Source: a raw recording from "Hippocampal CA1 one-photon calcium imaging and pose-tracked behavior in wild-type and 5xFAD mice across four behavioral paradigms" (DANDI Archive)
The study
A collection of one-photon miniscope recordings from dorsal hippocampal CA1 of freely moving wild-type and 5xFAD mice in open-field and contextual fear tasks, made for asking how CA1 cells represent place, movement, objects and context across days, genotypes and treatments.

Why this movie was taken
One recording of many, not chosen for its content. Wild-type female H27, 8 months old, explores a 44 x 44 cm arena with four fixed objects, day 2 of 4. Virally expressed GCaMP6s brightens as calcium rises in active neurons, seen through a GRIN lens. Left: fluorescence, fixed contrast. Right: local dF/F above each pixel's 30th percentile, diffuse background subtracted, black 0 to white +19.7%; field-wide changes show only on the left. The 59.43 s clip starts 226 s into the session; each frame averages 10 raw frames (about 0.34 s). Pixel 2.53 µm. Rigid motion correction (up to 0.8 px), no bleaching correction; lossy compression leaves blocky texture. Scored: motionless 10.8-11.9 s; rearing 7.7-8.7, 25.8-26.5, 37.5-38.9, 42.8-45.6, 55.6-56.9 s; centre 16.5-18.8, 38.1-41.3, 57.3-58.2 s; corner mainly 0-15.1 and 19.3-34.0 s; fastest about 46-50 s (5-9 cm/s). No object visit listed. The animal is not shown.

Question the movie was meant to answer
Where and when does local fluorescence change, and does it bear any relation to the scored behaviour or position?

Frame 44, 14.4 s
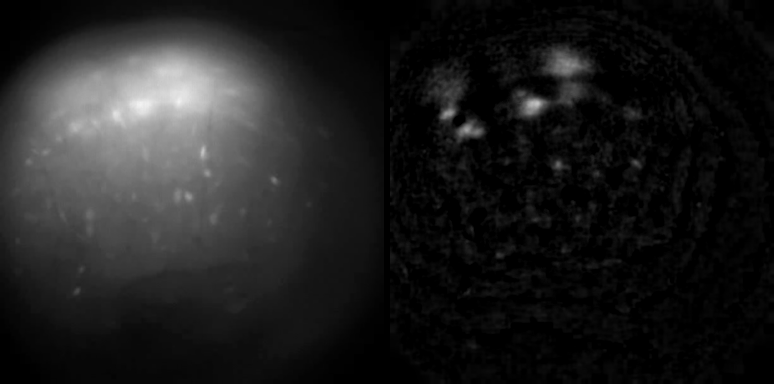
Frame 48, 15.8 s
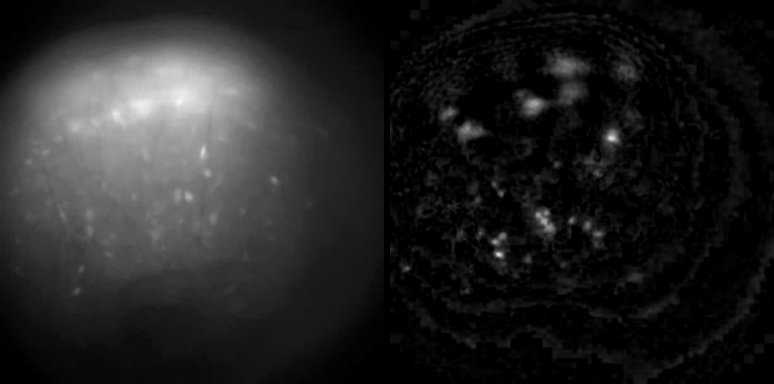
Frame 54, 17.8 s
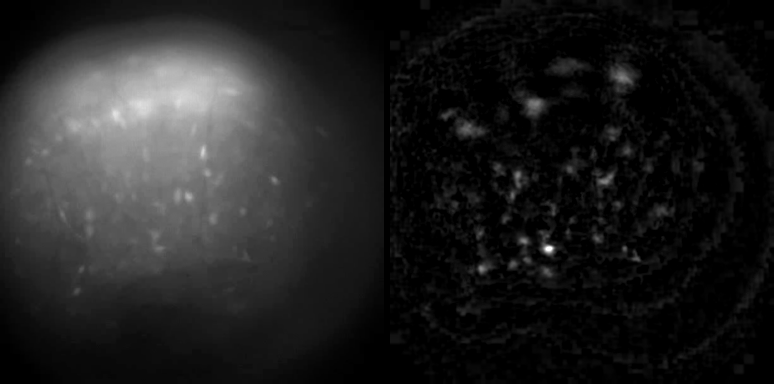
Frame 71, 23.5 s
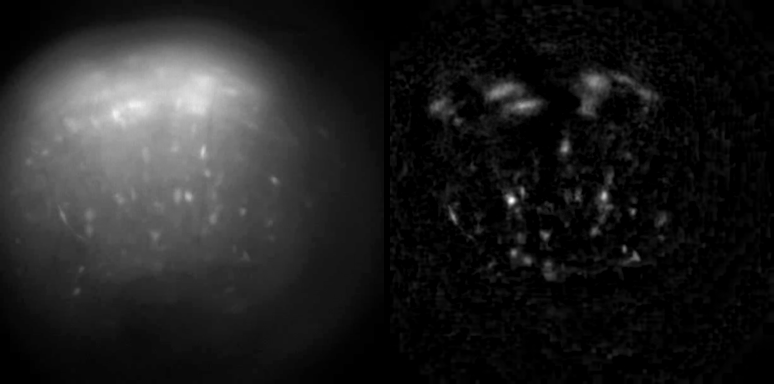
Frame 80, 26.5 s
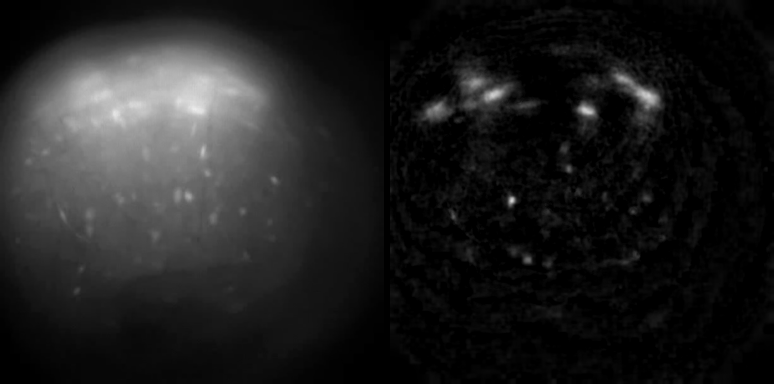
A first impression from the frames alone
Diffuse fluorescence away from the band rises just before the mouse leaves the corner, twice. Seen and measured in the notes: raw fluorescence away from the band climbs from about 14.8 s and 32.2 s, ahead of the scored corner exits at 15.1 and 34.0 s, by roughly 10-25%, but only 2-4% in the band. It broadly follows speed. Inference: a regional input or arousal signal that precedes departure, carried by neuropil or out-of-focus cells. Movement-linked blood absorption is a real alternative, but it would also have to explain the weak change in the band. With only two exits and coarse scoring, a lead over departure is not established.

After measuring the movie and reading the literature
Background glow follows movement; no early warning shown
In this hippocampus recording the diffuse glow brightens around two moments when the mouse leaves a corner, but across 18 exits in six clips it does not reliably brighten beforehand, and in all six clips it rises and falls with walking speed.

What could not be tested comes first. Behaviour is known only as zone times and 2 s speed means, so nobody can say from these clips whether fluorescence leads movement onset; image jitter did not work as a substitute. There is no calcium-independent channel.

The brightening itself is real. Away from the bright band, raw fluorescence rose 18.7% around the 15.1 s corner exit and 16.5% around the 34.0 s exit; the band mean rose 3-5%. Onset was 14.75 s, one averaged frame before the first exit, and about 32.9 s, with 43% of the rise complete before the second. The third exit in the clip had no rise.

The lead does not repeat. Across 18 exits in six clips from five wild-type mice, only 3 were strikingly bright in the second before exit and 11 of 18 exceeded the median (p 0.18). Brightening after exit is common: 15 of 18 (p 0.008), and 13 of 16 without the original pair (p 0.03). This fits an animal that has started walking, since it must move to cross a zone line.

Speed coupling does repeat: r 0.51-0.90 in 6 of 6 clips, best at zero lag, and 0.44-0.91 after detrending, though the main clip falls from 0.70 to 0.45. Movement-linked CA1 calcium activity is already known in cells of freely moving mice (PMC4221229), with a synchronous subpopulation rise at run onset in virtual reality (PMC12712063).

The carrier is less certain. Light outside the lens stepped up 56-65% at both exits, probably stray arena light (inference), about two grey levels against twelve in the tissue. Dark-structure contrast rose as much as background in event 1 but less in event 2 and in the largest rise of another mouse; bright-spot contrast exceeded background in event 1 but not in event 2. A common gain change is therefore not excluded. Simple blood absorption fits poorly in sign (established knowledge) and in timing: rat CA blood volume follows running by 0.8-1.6 s (PMC7713412).

The weak band mean is not evidence of a spared region: its pixels changed in opposite directions, and in the four other mice the brightest zone followed speed. H27's band followed speed weakly on day 2 and late on day 3, a lead from one animal.

Commitment: movement-related calcium fluorescence about 65%, gain change 20%, preparatory input 10%, stray light alone 5%. Seen: the rises, speed coupling, off-lens steps, no reliable pre-exit brightening. Inferred: calcium as carrier and any cause.

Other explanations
1. Preparatory or arousal input before movement: about 10%; not excluded. For: onsets before zone crossing in 2 of 3 exits here; LC axons in CA1 ramp over 2 s before motion (PMC11540301). Against: 3 of 18 exits with strong pre-exit brightness, p 0.18. A lead over movement itself is untested.

2. Common gain change (blood absorption, focus, illumination): about 20% as the main cause. For: in event 1 dark-structure contrast rose as much as background (1.097 [1.046-1.208] vs 1.090), nearly so in H27 day 3 (1.146 vs 1.167), and partly elsewhere. Against: smaller than background in event 2 (1.031 [1.002-1.077] vs 1.110) and in the largest rise of another mouse (1.381 vs 1.523); stray light also lowers this ratio. Band pixels of opposite sign are not decisive, since independent cells could overlie a gain. Rat CA blood volume follows peak speed by 0.8-1.6 s (PMC7713412); more absorption should dim the image (established knowledge).

3. Stray arena light: shown to contribute, about 5% as main cause; too small, and later than the middle-field onset.

4. A separate input sparing the band: weak. The band mean averages opposed pixels; in the four other mice the brightest zone follows speed too (r 0.49-0.89).

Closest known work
Nearest: PMC4221229 (opened): freely moving CA1 one-photon imaging; event rate higher in active than inactive periods (0.82 vs 0.63 events/min/cell). Same: CA1 calcium goes with movement. Differs: extracted cells, GCaMP3, 1 min bins. What is left here is only that the raw background of these six clips does likewise.

PMC12712063 (opened): a CA1 pyramidal subpopulation rises synchronously at run onset, another is suppressed; VR task, neurons not background.

PMC11540301 (opened): LC axons in CA1 ramp 2 s before motion; axons, VR.

PMC6338468 (opened): striatal cholinergic neuropil rises about 2 s before somatic events; other region and cell type.

PMC7713412 (opened): rat hippocampal blood volume follows running speed by 0.8-1.6 s; bears on the absorption rival.

PMC13400744 (no match), PMC7047771 and PMC12219470: opened, not informative for this.

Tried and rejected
Least-variable spots as a gain test: biased by selection, replaced by shadows and bright spots chosen from the mean image, result mixed. Regressing out dim pixels: invalid in the three cropped videos, where they carry tissue signal and speed correlation falls to -0.23, -0.07 and 0.35; in rec_16240084 they are black. In the two H27 clips, where they are mostly off-lens, correlation survives (0.74, 0.73). Image jitter as movement proxy: a first script failed, the second showed no usable tracking of speed. PCA: first component 52%, mainly outside the band, mixed sign within it.

Averaging and excerpting: 10-frame averaging limits timing to 0.34 s and could hide or shift a sub-second lead. The clip excerpt holds only three exits, which could make two look like a pattern. The left panel has fixed contrast and no baseline subtraction, so display scaling did not create the rise. Lossy compression affects fine texture and so the contrast tests, but is unlikely to make a 17-19% regional rise (inference).

